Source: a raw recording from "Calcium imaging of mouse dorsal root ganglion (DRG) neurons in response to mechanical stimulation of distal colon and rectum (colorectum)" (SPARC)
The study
The authors image dorsal root ganglia (DRG, clusters of sensory nerve cell bodies) still connected to the mouse colorectum ex vivo, to characterise how colorectal sensory neurons respond to mechanical and chemical stimuli and where they lie across the thoracolumbar and lumbosacral ganglia.

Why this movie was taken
It is one of many recordings, covering different ganglia, mice and stimuli, and was not chosen for what it shows. It films the S1 ganglion of a 20.8-week-old male, zymosan group. VGLUT2 sensory neurons express the calcium sensor GCaMP6f (brighter when calcium rises); widefield. The file name suggests graded colorectal distension, 15 to 60 mmHg; onset times are not recorded. Only a small share of a ganglion's neurons serve the colon. Top: fluorescence, reduced in size. Bottom: same field, aligned, showing each spot's rise over its baseline relative to its surroundings (black none, white 5%), lightly smoothed; whole-field changes are hidden, and focus shifts, movement, drifting debris or dust can also light it up. 175 frames, 0 to 34.8 s, one kept in 12, so brief events can be missed. Scale unknown.

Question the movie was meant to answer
Do any neurons in this ganglion change their calcium signal during the recording, and if so where and when?

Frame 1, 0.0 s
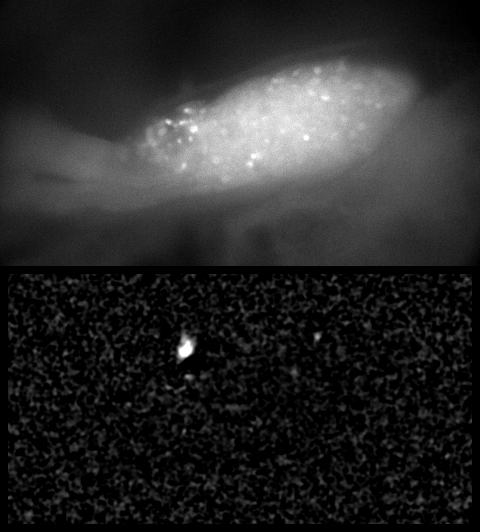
The tissue is an S1 dorsal root ganglion, a packed cluster of sensory cell bodies tapering into a nerve trunk at one end. Each pseudounipolar neuron sends one axon branch to the periphery and another to the spinal cord. A colonic afferent opens mechanosensitive channels when the gut wall stretches. Its spikes travel up the axon, and if they invade the soma, voltage-gated calcium channels open and GCaMP6f brightens, typically within a fraction of a second and fading over a second or so. Distension, suggested by the file name, would test which few VGLUT2 neurons serve the colon and at what pressure; zymosan, an inflammatory agent, can sensitise such afferents in other work.

At the start, most of the ganglion glows diffusely, with scattered brighter somata and a tight group at the tapered end. Steady brightness can mean strong expression, raised resting calcium or damage, so it does not show firing. The strongest rise over baseline lies just outside the ganglion's margin, beside that group, where no soma is resolved; it is probably drifting material or displaced tissue. A faint rise coincides with a bright soma along the same margin farther from the taper, and another with the tapered-end group. These could be slight calcium elevations or small shifts; one frame cannot decide. No population response is evident.

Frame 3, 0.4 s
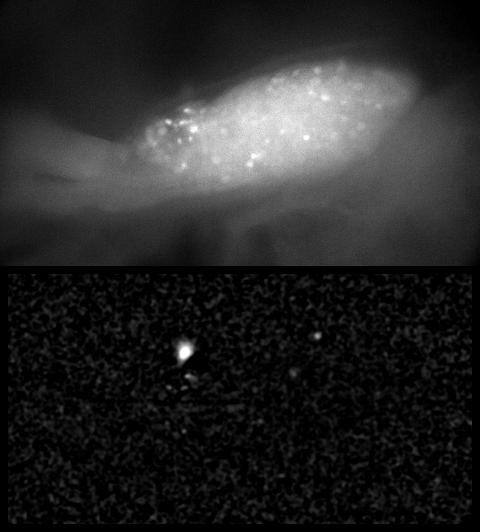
No neuron begins a clear new calcium response in this interval. The soma along the margin away from the taper stays slightly above baseline, perhaps a little more distinctly than before, without the fast rise and decay expected after a burst of spikes. Its persistence argues against random noise, but could mean a slowly changing calcium level or a small change in focus.

At the tapered end, the faint signal now resolves into several small spots that match individual bright somata. Neighbouring colonic afferents could be weakly active together, but so many of the brightest cells lying slightly above baseline at once, with no visible onset, fits slight tissue movement or focus change at least as well.

The strong patch outside the ganglion becomes rounder and its core shifts slightly toward the margin. A calcium rise in a fixed soma would brighten in place, so this supports the earlier reading of loose material or displaced tissue. Most of the ganglion remains quiet at this sensitivity.

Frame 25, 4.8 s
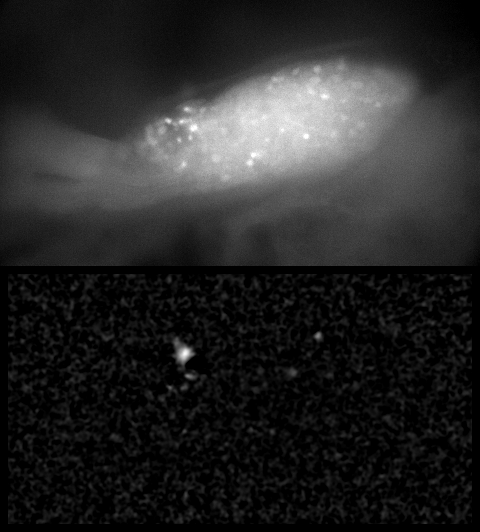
A small site on the opposite margin of the tapered end brightens briefly, possibly a few spikes in one sensory neuron. It is detectable by about 1.0 s, clearest near 1.8 s, at about 3% over its surroundings once noise is averaged, and gone by 2.6 s. In earlier work on this preparation a single spike usually raised somatic GCaMP6f by more than 3%, fading within 1 to 2 s (PMC6513768), so the size and timing suit firing. The ganglion is still throughout, which argues against movement, but no soma is resolved there, so it remains a candidate.

The soma along the margin away from the taper and the small cluster at the tapered end stay slightly above baseline without onset or decay, as does a blurred spot inside the ganglion, possibly a deeper neuron.

From 4.4 s the whole ganglion shifts by about a fifth of a soma's width toward the loose material's side. Other recordings of this ganglion also shift between 4 and 5.5 s, so a stimulus probably starts here. The patch outside the ganglion strengthened and weakened repeatedly before this, yet stayed in place, as a tethered scrap of tissue would.

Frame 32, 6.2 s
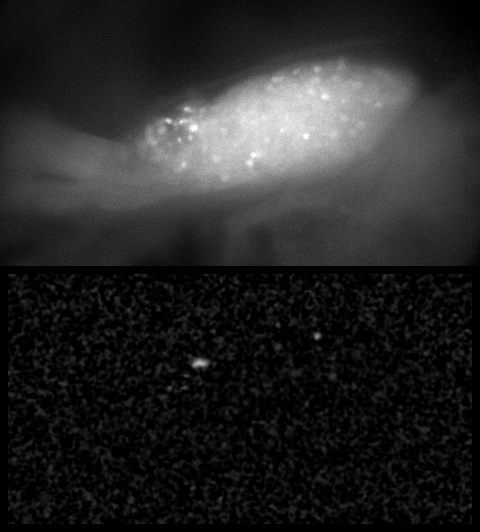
Two sites on the ganglion's margin opposite the steady soma brighten briefly, just after the whole ganglion shifted, and could be sensory neurons answering the start of a stimulus. The first, away from the taper, appears at 4.8 s, reaches nearly 3% over its surroundings at 5.0 s, stays in place to 5.6 s and is gone by about 6.4 s: a fast rise and a decay within about a second. The second, at the tapered end, rises by 5.2 s, peaks near 5.7 s and fades by 6.2 s, at the site that brightened near 1.8 s. The ganglion holds still at its new position from 4.8 s, so a simple displacement would have left a lasting step rather than a transient. The first site is also active in this ganglion's other recordings, including under mucosal shear, at unrelated times, so spontaneous firing is as possible as a response to distension. No soma is resolved at either site.

The patch outside the ganglion fades, then re-forms as a flatter spot closer to the margin, over ground that had been below baseline, which supports displaced material or tissue rather than firing. The steady soma and the blurred interior spot decline very slightly.

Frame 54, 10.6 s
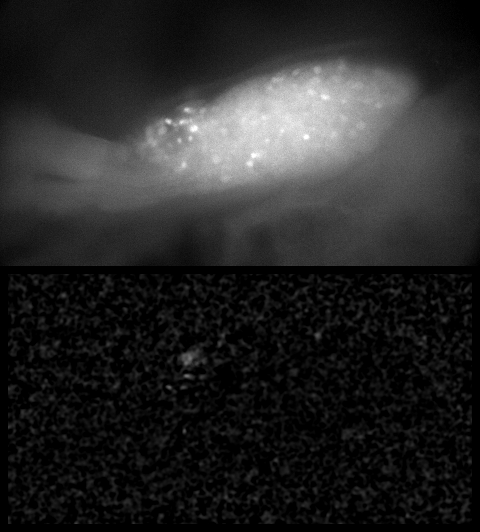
No neuron gives a convincing calcium response here; the ganglion itself moves instead. It stays displaced until about 9.2 s, then slides part of the way back by 9.4 s and holds there. A hold of about 4.8 s matches the 5-second pressure steps used on this preparation in earlier work (PMC6513768), so this was probably the first distension step and its release, read from tissue movement rather than from a pressure record. No transient appears at the release, and the ganglion's mean fluorescence does not step with it.

The tapered-end somata persist weakly. The one nearest the loose material rises most clearly at about 7.0 and 10.6 s, when the patch outside the margin spreads away from the ganglion, which suits material passing over it or a small local displacement better than firing.

On the opposite margin of the tapered end, a bright soma stays faintly above baseline without peak or decay, and the marginal site beside it flickers at about 1% near 9.4 s, too weak to count. The steady soma farther along is a little weaker than at the start, part of a gradual decline.

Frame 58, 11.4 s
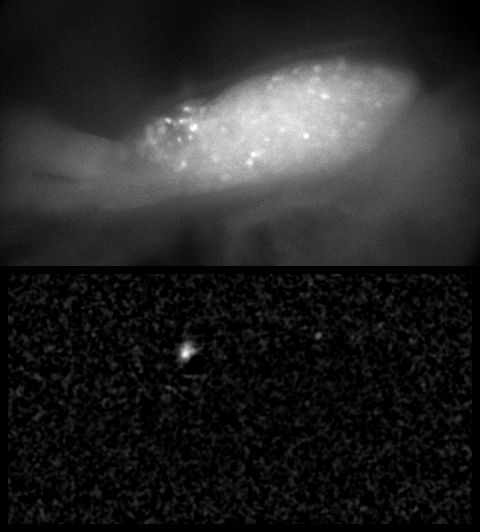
No neuron starts a convincing calcium response here, although the ganglion is pushed again. Between 10.8 and 11.2 s its somata shift together in the same direction as at 4.4 s, by about a sixth of a soma's width, about 6.4 s after the first push, so a second distension step has probably begun. If so, its onset evokes no transient at the earlier candidate sites and no population response.

The large change is outside the ganglion. The patch beside the tapered end becomes compact and much stronger, its core moves slightly away from the margin, and a below-baseline area opens only on its ganglion-facing side. That one-sided pairing is expected when material leaves one place and covers another, probably a tethered scrap of connective tissue swinging, whereas a firing soma would brighten in place.

The tapered-end somata fade slightly over the same interval, the nearest one thinning to a streak, which suits a small shift of bright cells better than spiking. The steady soma farther along persists, still lower than at the start, so its slow decline continues.

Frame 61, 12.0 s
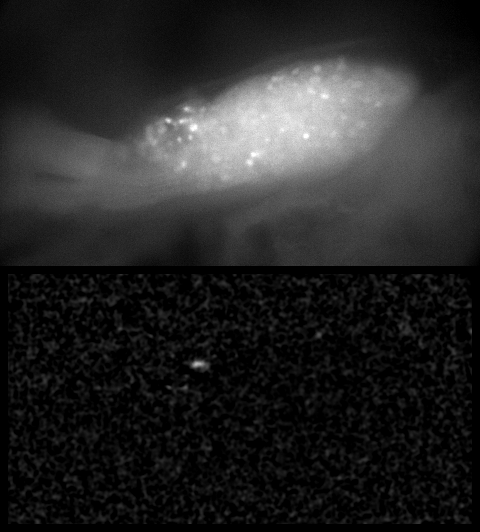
No neuron starts a convincing calcium response here; what changes is again the loose material beside the tapered end, which swings back toward the ganglion while the ganglion itself stays still. The patch dims in place by 11.6 s, and by 11.8 s a flatter spot lies nearer the margin, on ground that was below baseline at 11.4 s, and it holds there to 12.0 s. Dimming alone could pass for calcium clearing from a cell, but the jump into the vacated area could not. It repeats the inward shift seen near 6 s, so the material probably moves between two favoured positions, pushed perhaps by bath flow, which is not visible. It swings in this ganglion's shear recordings too, so distension is not needed to move it.

Two tapered-end somata remain faintly above baseline, one of them recovering by 11.8 s, while the streak on the nearest soma is lost. These changes are small and suit slight displacement better than spiking. The steady soma farther along stays in place through the swing and is slightly weaker at 12.0 s, in line with its gradual decline.

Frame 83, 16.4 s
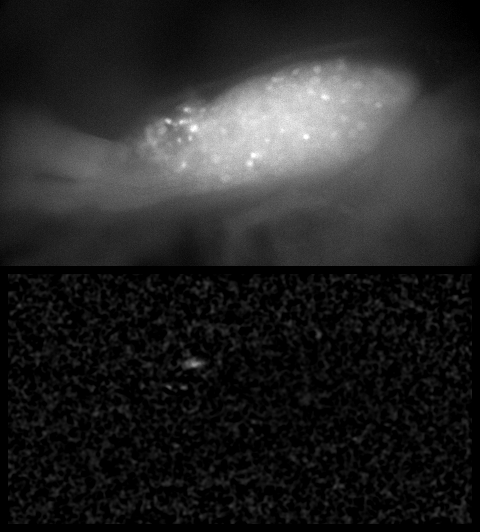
One small site near the ganglion's margin at the tapered end, opposite the loose material, gives this interval's strongest brief signal, and a short burst of spikes in a sensory neuron is the likeliest cause. It is a faint blur at 15.0 s, peaks at 15.6 s at about 7% over its surroundings, falls to half within about half a second and is gone by 16.4 s. It lies at the site that brightened near 1.8 and 5.7 s, and peaks while the ganglion is still, so neither a passing particle nor a shift explains it well. It lies beside the nearest bright soma rather than on it, so a dim or deeper neuron is probable, but its identity is unproved.

Between 15.8 and 16.0 s the ganglion slides back, about 4.8 s after the second push, probably the release of pressure. The other marginal site, first seen at 5.0 s, brightens weakly from 15.6 s and is gone by 16.6 s; it begins before the slide.

The loose material spreads and dims at 15.6 s, then flattens toward the taper by 16.4 s. Two tapered-end somata become clearer once the ganglion has moved, as displacement would predict. The steady soma keeps declining.

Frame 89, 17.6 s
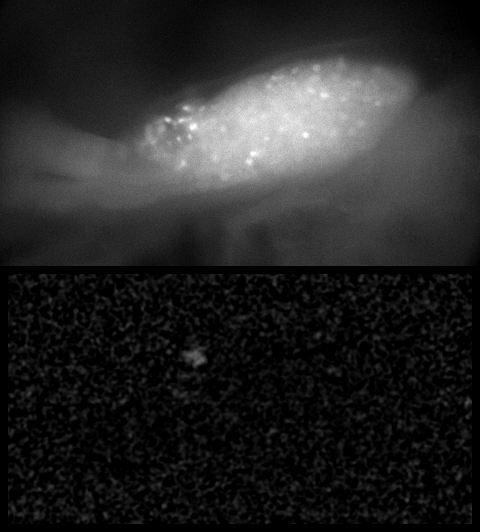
One marginal site away from the taper, active at 5.0 and 16.0 s, brightens again as the ganglion is pushed a third time. It rises at 17.0 to 17.2 s, before the ganglion moves, and is fading by 17.6 s. A few spikes in one sensory neuron would suit this, and the order argues against displacement as the cause; the signal is weak, however, and no soma is resolved there.

Between 17.2 and 17.6 s the somata shift together by about a quarter of a soma's width, probably the onset of a third distension step. Two tapered-end spots persist until then, joined by a third soma nearer the loose material that becomes clearest at 17.2 s; all weaken at 17.4 s and are lost by 17.6 s. Their shared loss during movement suits imperfect realignment or a focus change better than neighbouring afferents falling silent together. The once-steady soma farther along does not drop with them; it is indistinct because it has been fading gradually since the start.

Outside the margin, the loose material is compact until 17.0 s, then spreads away from the ganglion and dims, so a common pull may move both here.

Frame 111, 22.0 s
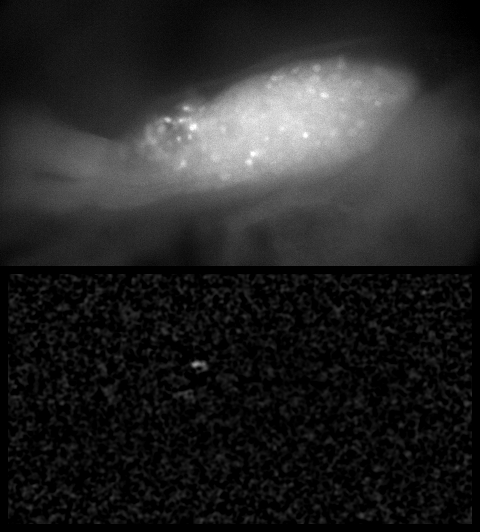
One sensory neuron near the ganglion's margin at the tapered end, opposite the loose material, probably fired again. A small spot is absent at 17.6 s, present from 18.0 to 18.8 s at 2 to 3% over its surroundings, weaker in the same place at 19.0 s and gone by 19.8 s. It is the 15.6 s site, at less than half the earlier amplitude. A rise and a fading in place suit a GCaMP6f transient after a few spikes, and repetition at a fixed site makes a passing particle unlikely. The cell still lies beside the nearest bright soma and is not resolved by itself. It begins just after the ganglion was pushed, so distension could have driven it, but it fades while the ganglion is still held displaced, and the site has also brightened well after or before such pushes.

The ganglion stays at its displaced position throughout, and the tapered-end somata stay lost apart from a faint streak at 22.0 s, which fits displacement. The loose material returns to the margin by 18.0 s, spreads outward at 20.6 s and is back by 21.2 s, again swinging between two positions while the ganglion is still. The once-steady soma remains indistinct.

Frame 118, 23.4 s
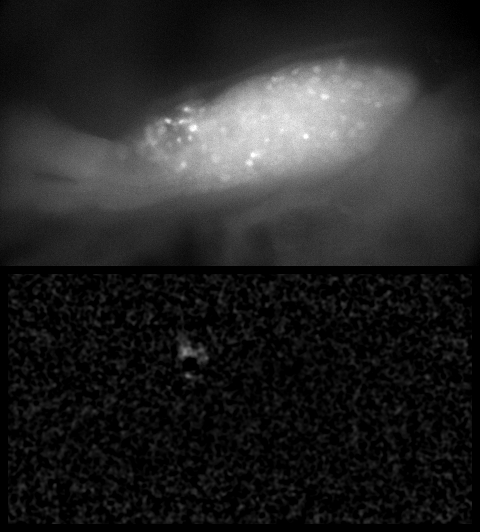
No neuron gives a convincing calcium response here; the ganglion slides back, and then the loose material beside the tapered end swings. Between 22.2 and 22.4 s the somata return together, about 4.9 s after the third push, probably as pressure is released. Two tapered-end somata then reappear faintly above baseline, as they were before that push, so their signal follows the ganglion's position rather than firing.

The material stays compact against the margin until 23.0 s, begins to extend at 23.2 s, and by 23.4 s has spread outward into a ragged arc, leaving a below-baseline gap where it had been. Calcium clearing from a cell would not move signal into neighbouring ground, so displacement still fits best.

A small spot appears on the ganglion side of that gap, faint at 23.2 s and clear at 23.4 s, matching the bright tapered-end soma nearest the material. Such a fast rise could follow a few spikes, and the ganglion is still at that moment. However, it begins exactly with the swing and on the one soma beside the material, so uncovering or local pulling is the likelier cause. The opposite-margin site is silent.

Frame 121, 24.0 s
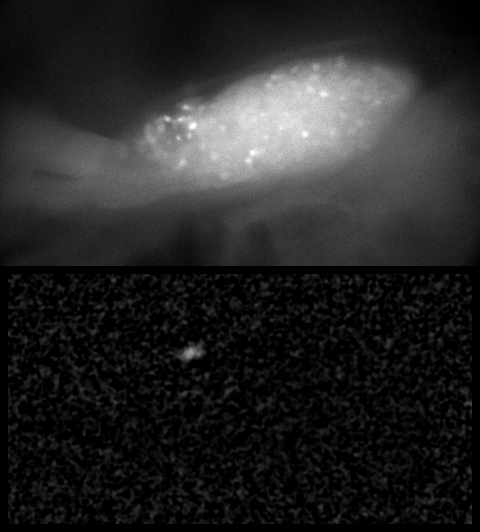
No neuron gives a convincing calcium response here, and the spot on the tapered-end soma nearest the loose material now looks even less like firing. It is lost by 23.6 s, within about 0.2 s, while the neighbouring below-baseline gap is still open, whereas somatic GCaMP6f in earlier work on this preparation took 1 to 2 s to return to baseline (PMC6513768). A brief local displacement, or material passing over the cell, is more likely.

The material gathers into a compact, brighter mass at 23.6 s, dims by 23.8 s and broadens at 24.0 s without returning to the margin. Between 23.8 and 24.0 s somata across the ganglion shift together toward that side, by about a third of a soma's width, the largest of the four pushes so far. Each push has come about 6.4 s after the last, so this is probably the fourth distension step. The two tapered-end somata that had reappeared drop out again with it, so their signal is set by position. No soma rises over baseline at the onset, and the ganglion as a whole does not brighten, so no population responds within this short interval.

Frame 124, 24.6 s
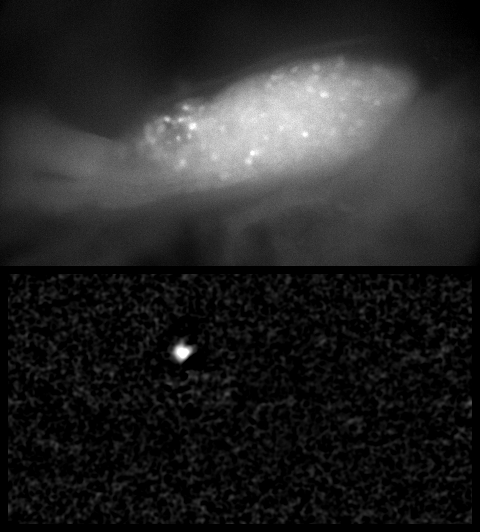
The loose material beside the tapered end gathers and swings again, and no neuron shows a convincing calcium response. From its broad shape at 24.0 s, the patch brightens by 24.2 s, becomes a compact, much stronger spot by 24.4 s, and still saturates the display at 24.6 s. A strongly firing sensory neuron could rise this fast, but the signal lies outside the ganglion, and its core moves toward the taper while the ground on its ganglion-facing side falls below baseline. A fixed soma would brighten in place. The same pairing appeared at 11.4 s, so the material has probably bunched up again in a position it visits repeatedly.

Faint parallel streaks cross the tapered end of the ganglion from 24.2 s onward, without matching individual somata. They begin just as the ganglion settles at its farthest displacement, so they are most simply edges left by imperfect realignment or a slight focus change, not spiking. The opposite-margin sites stay silent in the first half second of this probable distension step, and the once-steady soma farther along remains indistinct.

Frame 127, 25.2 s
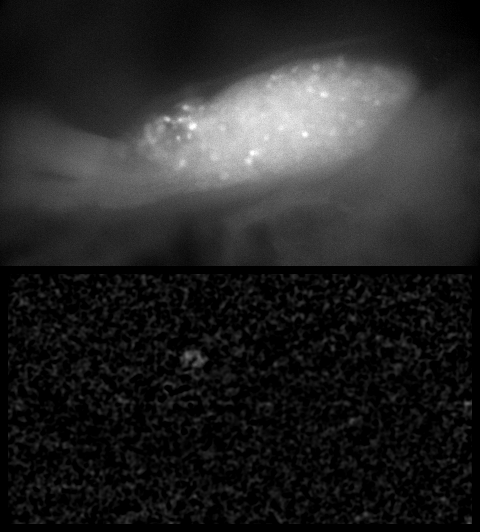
No neuron shows a convincing calcium response here; the loose material beside the tapered end relaxes from its bunched position. Its patch still saturates the display at 24.6 s, then dims almost in place through 25.0 s. That part alone could pass for GCaMP6f decay after a spike burst, but by 25.2 s only a faint, broken ring remains, shifted toward the ganglion and covering ground that was below baseline at 24.6 s. Calcium clearing from a fixed soma would not fill that ground, so a scrap of tissue unfolding or leaving focus as it swings back fits better.

The streaks across the tapered end persist as paired light and dark bands through the whole interval, although the material relaxes. The ganglion meanwhile stays at the displaced position it took at 24.0 s, so the streaks probably mark that held displacement rather than the material's swing. Both marginal candidate sites stay silent, so more than a second into the largest push, probably the strongest distension, neither has responded.

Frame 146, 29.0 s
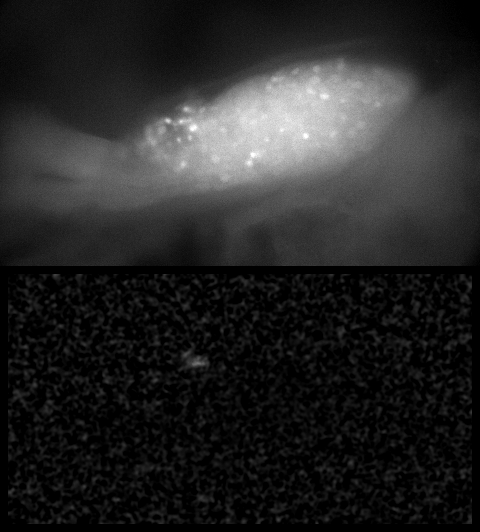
No neuron shows a convincing calcium response here, although the ganglion is held at its farthest displacement until 28.8 s, probably at the highest pressure. Both marginal candidate sites stay near the noise and the ganglion's mean fluorescence does not step, so neither a clear single-cell response nor a population response accompanies this hold.

The loose material settles against the ganglion, then swings out again. Its broken ring collapses by 25.8 s into a small, flat patch at the margin, which is strongest around 26.2 to 27.2 s. That stretch alone could pass for sustained firing in one cell, but the patch thins to an arc at 27.8 s, spreads outward at 28.4 s and is a dim, split smear by 29.0 s, which suits a tethered scrap rather than a fixed soma.

The faint streaks across the tapered end persist through the hold and are gone by 29.0 s, as the somata slide back together between 28.8 and 29.0 s, about 4.9 s after the push. They therefore followed the ganglion's position, not firing. A blurred spot inside the ganglion near 27.2 s is among these faint streaks and is not counted.

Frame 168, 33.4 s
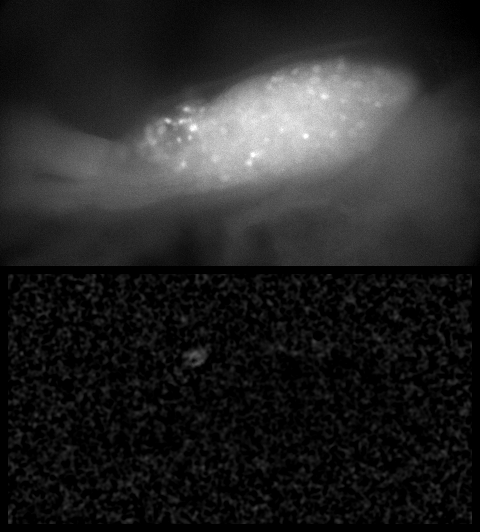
One sensory neuron on the margin of the tapered end, opposite the loose material, probably fired again. Its site is silent at 29.0 s, jumps by about 4% over its surroundings at 29.2 s, fades in place over about a second and is at baseline by 30.4 s. A rise within one frame followed by a slower decay is what GCaMP6f gives after one or a few spikes; earlier work in this preparation found more than 3% per spike, cleared in 1 to 2 s (PMC6513768). It is the 15.6 and 18.4 s site, beside the nearest bright soma. It begins just after the ganglion slides back at 28.8 to 29.0 s, so release of pressure could have triggered it, but the ganglion then stays still while the signal decays, so displacement alone does not explain it. The cell is not resolved, and its earlier activity was not tied to a release.

The loose material swings twice: it is compact and bright at 29.8 to 30.0 s, dim at 30.4 s and bright again at 31.2 s, each bright phase leaving a below-baseline area toward the ganglion. It then lies flat at the margin until about 33.0 s and becomes a faint ring by 33.4 s, which again fits displacement.

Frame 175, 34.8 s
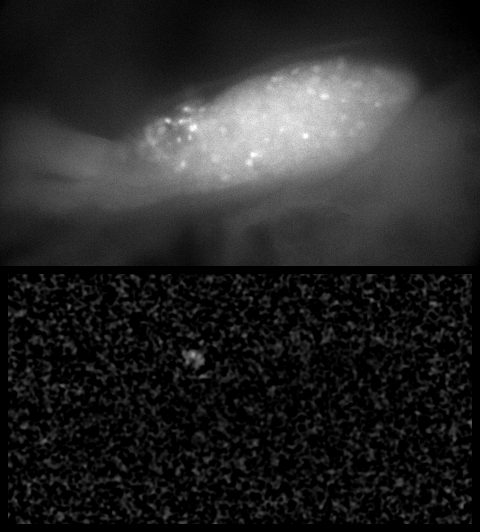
No neuron shows a convincing calcium response in this last interval; the loose material beside the tapered end swings through positions it has visited before. Its faint ring flattens against the margin by 33.6 s, loosens again at 34.0 s and becomes compact and bright by 34.4 s. A firing soma could rise that fast and fade as the patch then does, but the signal moves toward the taper and leaves a below-baseline area behind, so displacement still fits best. A streak near the adjacent somata at 34.8 s follows no cell's outline and appears as noise rises across the field, so it is not counted.

Over the whole recording, two small marginal sites gave repeated brief rises that suit spiking in single sensory neurons: one at the tapered end (1.8, 5.7, 15.6, 18.4 and 29.2 s) and one away from it (5.0, 16.0 and 17.2 s). Neither followed the four displacements of the ganglion, which probably mark the distension steps, in a consistent way, so spontaneous firing explains them at least as well as distension. No population responded. The ganglion may hold few colonic afferents, or brief firing between kept frames may have been missed.

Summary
The S1 ganglion holds the cell bodies of sensory neurons. Stretch of the colon opens mechanosensitive channels in an afferent's endings, and spikes that invade its soma let in calcium, which GCaMP6f reports. Over 34.8 s no population response appeared, but two small sites on one margin brightened briefly and repeatedly, probably single sensory neurons firing a few spikes. Bright somata stayed bright throughout, which reflects strong expression, raised resting calcium or damage rather than firing.

The whole ganglion was pushed aside four times, at about 4.5, 11.0, 17.4 and 23.9 s, and slid back about 4.9 s later each time. This ganglion's other distension recording repeats the pattern; its two shear recordings do not. It matches the 5-second pressure steps used on this preparation in earlier work (PMC6513768), so it probably marks the distensions. Tapered-end somata appeared and vanished with these moves, a displacement effect. The strongest signal, outside the ganglion, was probably a tethered scrap of tissue that swings with or without distension.

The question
Probably yes, in very few cells. The best candidate is a marginal site at the tapered end, opposite the loose material: about 7% over its surroundings at 15.6 s, about 4% at 29.2 s, and weaker near 1.8, 5.7 and 18.4 s, each fading within about a second. A second site, on the same margin away from the taper, rose by 2 to 3% at 5.0, 16.0 and 17.2 s. Both keep their place, and registration shows the fluorescence itself rising. No soma is resolved at either, so identification as neurons is likely, not proved. Neither follows the probable distension steps consistently: some rises come just after a push or release, others before, and none during the largest push. The large signals at 0.0, 11.4 and 24.6 s lie outside the ganglion and fit movement. Sparse frames may have missed brief firing, and without a pressure record the step times are inferred.

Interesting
1. The same two sites are active in other recordings of this ganglion: the second in all four examined, including shear, and the first strongly in the other distension recording (about 20 to 28 s and 32 s). They could be spontaneously active neurons, perhaps after zymosan, or colonic afferents with irregular responses. That the sites are real is fairly sure; the cause is not. All raw frames with a logged pressure trace, repeated distensions and colonic retrograde tracing would test it.

2. The soma that looked steady early on faded smoothly by about 6% relative to its surroundings over the whole recording, with no step at any ganglion movement. A shear recording in apparently the same focal layer starts no brighter and continues the fall. Bleaching or slow loss of calcium or sensor fits better than a decaying response. Recording again after darkness, with a calcium-insensitive reference marker, would separate these.

3. Somata at the tapered end stand out as unusually bright, with dark gaps between them. They could be damaged or calcium-loaded near the nerve, express more sensor, or simply lie in thinner, sharper tissue. The contrast is clear; its cause is not. A viability dye, a high-potassium challenge and sensor immunostaining would distinguish these.

